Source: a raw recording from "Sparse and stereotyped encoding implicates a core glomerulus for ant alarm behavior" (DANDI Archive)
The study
The authors image odour-evoked calcium signals in the antennal lobe, the brain's first smell centre, of living clonal raider ants (Ooceraea biroi). They ask how alarm pheromones are represented across its glomeruli and how alike this is between individuals. Ants received alarm pheromones, general odorants or paraffin oil (negative control).

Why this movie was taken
It is one recording of the general odorant set: 48% 3-hexanone, given from 2.3 to 7.3 s, to a 55-day-old adult worker. Olfactory sensory neurons express GCaMP6s (ObirOrco-QF2, 15xQUAS-GCaMP6s); their axons end in the glomeruli and brighten as calcium rises. Right antennal lobe, two-photon; up is lateral, right is anterior, though the picture may be rotated or mirrored. Left panel: fluorescence, dim planes brightened. Right panel: largest dF/F among the planes against the first two volumes, black for no rise or a fall, white for the top of this movie's own scale. Forty volumes at 0.83 per second, 0 to 47.18 s; 0.385 µm per pixel. Each frame is a maximum projection of 8 of 33 planes (35-140 µm deep), so depth is lost. Sideways movement was corrected; movement or depth drift can still cause speckle, patches or bright edges on the right. Bleaching was not corrected.

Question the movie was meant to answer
Does calcium in the sensory axons change around the odour pulse, and if so where, when and for how long?

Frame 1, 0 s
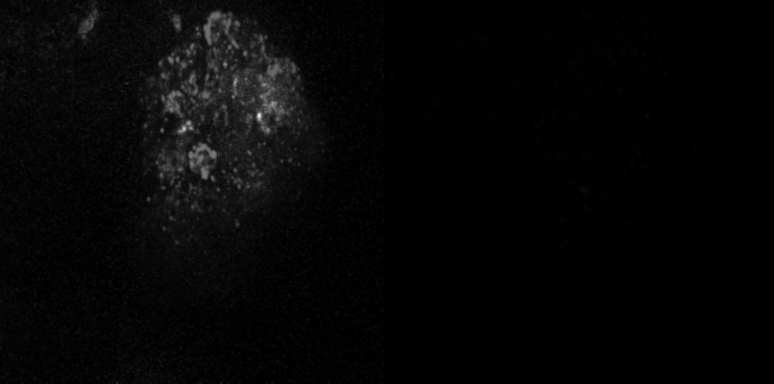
The sensory axons of this ant's right antennal lobe are at rest, before the odour arrives. Each olfactory sensory neuron sits in the antenna and sends its axon to a glomerulus, a knot of neuropil where it meets projection neurons and local interneurons. In insects generally, neurons with the same receptor converge on the same glomerulus, so an odour becomes a spatial pattern of active glomeruli; clonal raider ants have about 500. Odorant opens receptor-Orco channels, the neurons spike, and calcium enters their terminals, where GCaMP6s brightens as it binds it. Because Orco drives the indicator, the signal reports sensory input, not the output of projection neurons.

The resting indicator already outlines the lobe as granular clumps and puncta, probably axon terminals packed into glomeruli, including one compact, rounded cluster. Its uneven brightness may reflect axon density, expression, depth or resting calcium, so a bright glomerulus is not necessarily an active one. The dF/F map is almost black, as expected, since this volume is part of its own baseline. The 3-hexanone pulse, starting at 2.3 s, will test which glomeruli receive input, how soon, and whether calcium falls when the odour ends or outlasts it.

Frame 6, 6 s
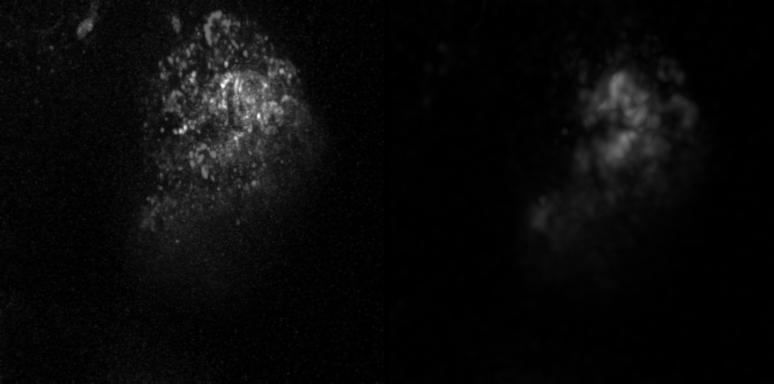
The sensory axons are now responding to 3-hexanone, with calcium climbing steeply in part of the lobe while the odour is still on. The map stays nearly dark until 3.6 s, shows a weak rise in the lobe's core at 4.8 s and a much stronger one at 6 s. The lag after the 2.3 s onset probably combines odour travel to the antenna with GCaMP6s's slow rise.

Input is strongest in two neighbouring central regions divided by dark seams, probably several adjacent glomeruli merged by the projection. Weaker rises reach a curved patch at the nearby margin and a distant patch that was dim at rest. The bright resting clumps at the lobe's tip barely change, so resting brightness did not predict activity. This uneven pattern fits receptor-specific recruitment.

The faint patches at 2.4-3.6 s could be movement: puncta shifted then, and the rounded cluster has since partly faded, suggesting depth drift. That would not readily explain the broad, growing central rise.

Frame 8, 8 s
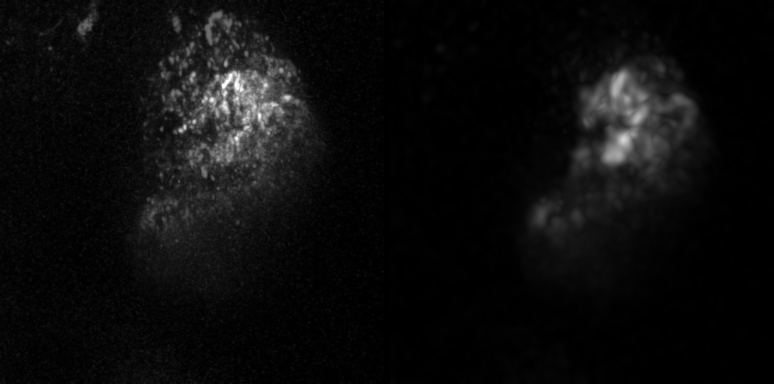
The sensory axons keep gaining calcium as the odour ends, and the response is still climbing a second after the valve closes at 7.3 s. The mean rise across the central glomeruli goes from about 140% over baseline at 6 s to 190% at 7.3 s and 240% at 8.5 s, so closing the valve has not yet slowed it. The rise is no longer as steep as just before 6 s. Odour lingering at the antenna, continued receptor neuron firing and slow unbinding of calcium from GCaMP6s could all hold the signal up past the offset, but the further gain suggests that calcium is still entering.

The pattern mostly strengthens in place. The two central regions remain dominant, with a compact patch in one of them now strongest. The curved marginal patch and the distant patch also brighten, the latter joined by weak neighbours, while the clumps at the lobe's tip stay nearly unchanged. Most glomeruli that are active now had thus probably been recruited by 6 s, and their input then grew. A small broken ring near the margin at 6 s has faded, perhaps through movement.

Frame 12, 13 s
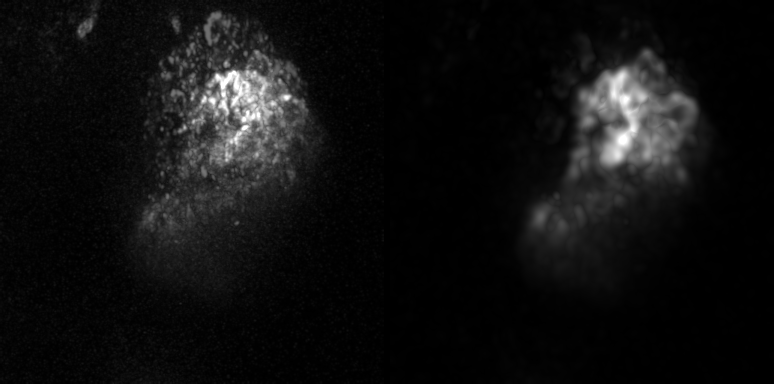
The sensory axons keep their calcium raised for about 6 s after the valve closed, and the central response grows again. It pauses near 9-10 s, creeps up by about a fifth between 8.5 and 12.1 s, then jumps by nearly a third at 13.3 s. Slow unbinding from GCaMP6s could prolong a signal but not produce a new rise. If the rise is real, calcium must still be entering, probably because odour lingers at the antenna or the receptor neurons keep firing.

The active area also widens. An arched patch toward the lobe's tip emerges by 10.9 s, and the neuropil between the centre and the curved marginal patch fills in, suggesting that weaker or slower glomeruli join after the pulse. The two central regions now look bridged.

The distant patch gains only about a tenth at 13.3 s, which argues against a uniform brightness change. The rounded cluster that was clear at rest loses most of its outline in that same volume, however, so depth drift may exaggerate the rise.

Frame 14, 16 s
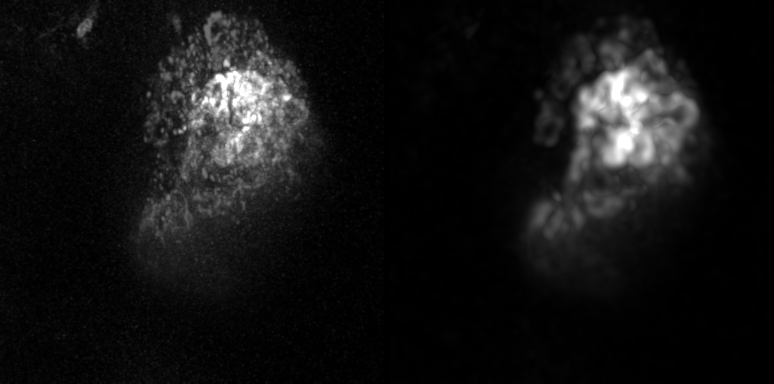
The sensory axons raise calcium again, more than 8 s after the odour ended, and the rise now reaches well beyond the original glomeruli. The two central regions hold their level at 14.5 s, so the 13.3 s jump was not one volume's flicker, then brighten by about a fifth and broaden at 15.7 s, with a second lobe strengthening beside the compact patch.

Weak rises also appear in neuropil that had been quiet: the side opposite the curved marginal patch, the lobe's tip and the band toward the distant patch. Several are ring-shaped. In honeybees, sensory axons from three of the four antennal tracts end in a glomerulus's outer rind and leave its core free (PMC3807565), so these are probably single glomeruli outlined by their terminals.

Lingering odour or prolonged firing could drive this late, broad input, but so could activity unrelated to the odour. Drift remains a serious alternative: rounded outlines emerge in the fluorescence too, the rounded cluster seen at rest is almost lost, and the distant patch changes shape as it brightens slightly, as if different depths had entered view.

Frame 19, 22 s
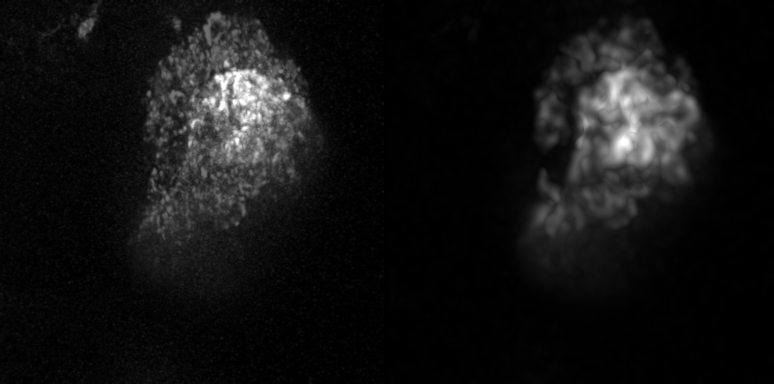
The sensory axons in the central glomeruli have passed their peak, and their calcium is now falling slowly. The two bridged regions are brightest near 16 s, when the mean rise is about 470% over baseline, and lose about a fifth by 22 s, almost 15 s after the pulse ended. The compact patch remains strongest and the curved marginal patch nearly holds. GCaMP6s usually decays within a few seconds or less, so this long tail probably reflects dwindling input, from clearing odour or receptor neurons slowly ceasing to fire, rather than indicator kinetics alone.

The weakly active neuropil lags behind: the lobe's tip brightens until about 19 s and then slips back a little, while the side opposite the curved patch gains until about 21 s. Bleaching could contribute to the central decline but cannot explain these rises. Late, weak input could, but so could depth drift: a thin strip appears beside the distant patch, which holds until about 18 s and then dims slightly as it changes shape. A bright loop at the tip stays recognisable as the tip brightens, which argues against a wholesale change of depth there. The central decline could be partly drift too.

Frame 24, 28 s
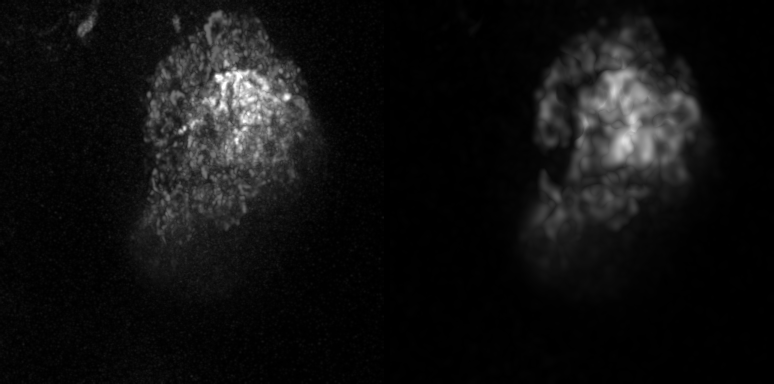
The sensory axons in the central glomeruli keep losing calcium slowly, yet remain clearly above baseline at 28 s, about 20 s after the odour ended. The compact patch, its bridged neighbours and the curved marginal patch all lose about an eighth of their rise over 6 s. The active regions largely keep their shapes and seams, so the same terminals are probably quieting in place, and depth drift explains this decline less readily than the earlier changes. Dwindling receptor neuron input remains the likeliest cause, with slow calcium clearance a possible contributor.

The late, weaker neuropil does not follow. The side opposite the curved patch gains almost a fifth more and is at its brightest near 28 s, while the lobe's tip dips at 25 s and recovers. The distant patch and its band dim a little. Some weak glomeruli may therefore still be receiving growing input, but a slow change in depth could also produce such a rise. A few brighter puncta reappearing beside the centre in the fluorescence suggest some movement continues.

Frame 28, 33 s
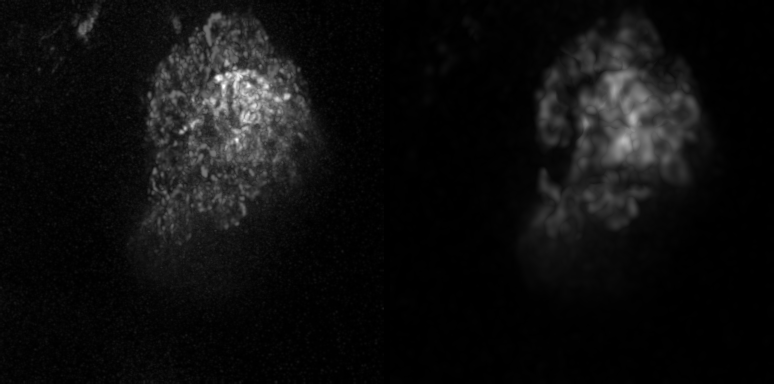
The sensory axons in the central glomeruli continue their slow loss of calcium, down about a quarter in 5 s, but about 25 s after the odour ended they are still well above baseline. The compact patch and its neighbours dim while keeping their seams and shapes, as expected if the same terminals are quieting together. No new region is recruited within the lobe. Receptor neuron input is probably still dwindling; bright resting puncta beside the centre are not dimming with it, so bleaching is unlikely to explain much of the fall.

The weaker neuropil at the lobe's tip and opposite the curved marginal patch declines less, so the contrast between strong and weak glomeruli shrinks. This could mean that weak input persists, but a lasting depth offset would look the same. Some drift is likely: the rounded cluster that was clear at rest is re-emerging in its old place, the central response drops in a small step at 30 s, and faint puncta, perhaps axons, appear outside the lobe from 29 s. Part of the central decline may therefore also be drift.

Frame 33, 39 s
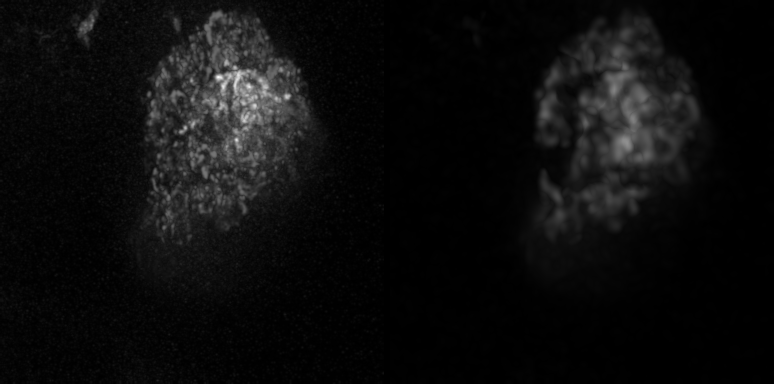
The sensory axons in the central glomeruli are still slowly losing calcium, yet about 31 s after the odour ended they remain above baseline. Their mean rise has fallen below half its peak by about 35 s. The compact patch is still the strongest spot but is dimmer, as are its bridged neighbours. The distant patch and its band fade slightly too, and no new region joins in. This fits receptor neuron input tapering off across the responding glomeruli; bleaching would also lower all of them, but the bright resting puncta hold most of their brightness.

At 34 s the lobe's tip brightens by more than a quarter while the compact patch dims and loses its shape. By 36 s the tip is back at its earlier level and the compact patch has regained its outline, though not its brightness; the lobe beside it partly recovers. So brief and opposite a change is more likely movement than a burst of input. The same central pattern then returns, which supports the same terminals quieting in place.

From 36 s a dark-centred ring stands out beside the compact patch, probably one glomerulus with terminals in its rind, though a small depth shift could have revealed it.

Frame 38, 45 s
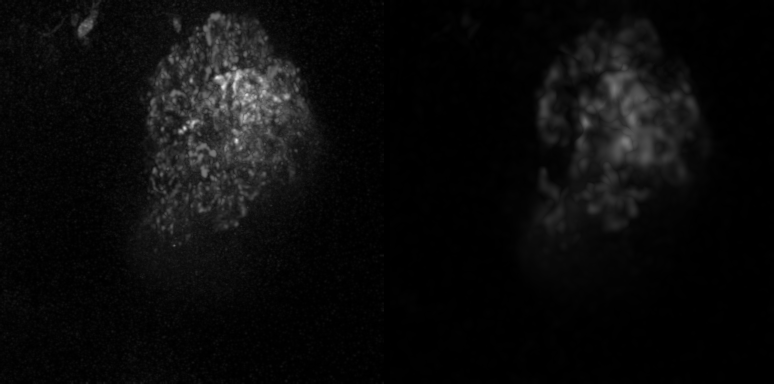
The sensory axons are slowly losing calcium across most of the responding lobe, yet about 37 s after the odour ended the central glomeruli still sit above baseline. The compact patch dims and narrows, while its bridged neighbours keep their seams, so the same terminals are probably still quieting in place. The distant patch and its band fade too. The weaker neuropil at the lobe's tip and opposite the curved marginal patch, steadier earlier, now also dims. So shared a decline fits tapering receptor neuron input; bleaching would look similar, but bright resting puncta beside the centre have not dimmed with it. At 42 s the compact patch and its neighbours brighten by about a fifth and fall back by 44 s. The tip, the distant patch and the curved patch do not share this, so a small movement is likelier than renewed input.

From 40 s a small spot sharpens where the centre meets the dark gap before the curved marginal patch's opposite side. It lies beside bright puncta, and clusters nearby change shape in the fluorescence, so a depth shift is likelier than a newly active glomerulus.

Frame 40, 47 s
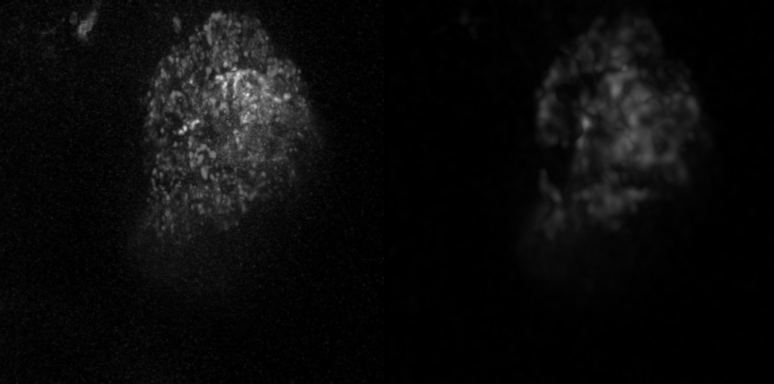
The sensory axons in the central glomeruli end the recording at about 30% of their peak rise, about 40 s after the odour stopped, so their return to rest is not captured. The compact patch, long the strongest spot, fades into its neighbours by 47 s, while the small spot beside the bright puncta stays bright, probably through displacement. The band beside the distant patch flattens into a streak in the last volume, as it did briefly a few seconds earlier, while the distant patch itself holds steady. Such flickering outlines are more likely movement during the scan than new input.

Overall, calcium rose unevenly across the lobe from about 4.8 s, peaked centrally near 16 s and declined slowly. The early central rise is the firmest evidence of an odour response. The late, weaker spread and the long tail could reflect lingering odour or prolonged receptor neuron firing, but depth drift may contribute to both. Paraffin oil and repeat trials would be needed to tie them to 3-hexanone.

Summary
Olfactory sensory neurons carry odour signals from the antenna to the glomeruli, where their axons contact other neurons. Neurons sharing a receptor generally converge on one glomerulus, so an odour becomes a spatial pattern of input, reported here by GCaMP6s in the axons.

At 0 s the resting axons outline the lobe. During the 3-hexanone pulse (2.3-7.3 s), calcium rises weakly in the core at 4.8 s and strongly by 6 s, in two neighbouring central regions, with less at the curved margin and in a distant patch. It still climbs a second after the valve closes, pauses near 9-10 s, grows again at 13 s and peaks centrally near 16 s at about 470% over baseline. Weaker signal spreads from 16 to 22 s to the lobe's tip and the side opposite the curved margin. The centre then dims slowly, largely in place, to half its peak by about 35 s and 30% at 47 s. Lingering odour or prolonged firing could sustain the signal; drift also shapes it, and bleaching probably adds little, since bright resting puncta persist.

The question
The movie answers partly. Where: sensory axon calcium clearly rises, most strongly in the central glomeruli, more weakly at the curved margin and in the distant patch. When: it starts between 3.6 and 4.8 s, is steep at 6 s while odour is on, and peaks near 16 s. How long: at least 40 s after offset in the centre, but its end is not recorded. The frames at 4.8-8.5 s give the firmest evidence, those at 13-16 s the peak, and those at 22-47 s the slow decline. Another 3-hexanone recording from this ant shows the same early central pattern, but it peaks near 10 s at about a quarter of this size and does not spread to the tip. The early response is therefore repeatable; the second rise and late spread, during which structures also shift, are not. Without paraffin oil, the movie cannot prove that 3-hexanone itself, rather than solvent or airflow, is the cause.

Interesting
1. Weak signal reaches the tip and opposite margin only by 16-22 s. Less sensitive receptors may respond slowly to a concentrated odour; 48% 3-hexanone often evokes very broad responses in two-week-old ants of this species, but not in two-month-old ones (PMC11265976). Low confidence, since depth drift could reveal these terminals. Test with a concentration series, odour measured at the antenna, and a calcium-insensitive marker for volume registration.

2. The rounded cluster clear at 0 s loses most of its contrast by 17 s and regains about two thirds of it, in the same place, by 47 s; nearby bright puncta fade less and recover sooner. The cluster also fades, less deeply, in the other recording from this ant. Odour could suppress resting activity in some axons, directly or through presynaptic inhibition. Low confidence: the map hides decreases, overlying signal may mask the cluster, and drift fits well. Test with signed, depth-registered dF/F, then block inhibitory receptors.

3. Regions decay at different speeds. The arched patch toward the tip halves by about 28 s and the centre by about 35 s, whereas the neuropil opposite the curved margin is brightest near 28 s and still above half at 47 s. Receptor types may differ in response time course. Low confidence, because outlines shift between volumes. Test with repeated trials at faster volume rates, tracking identified glomeruli.

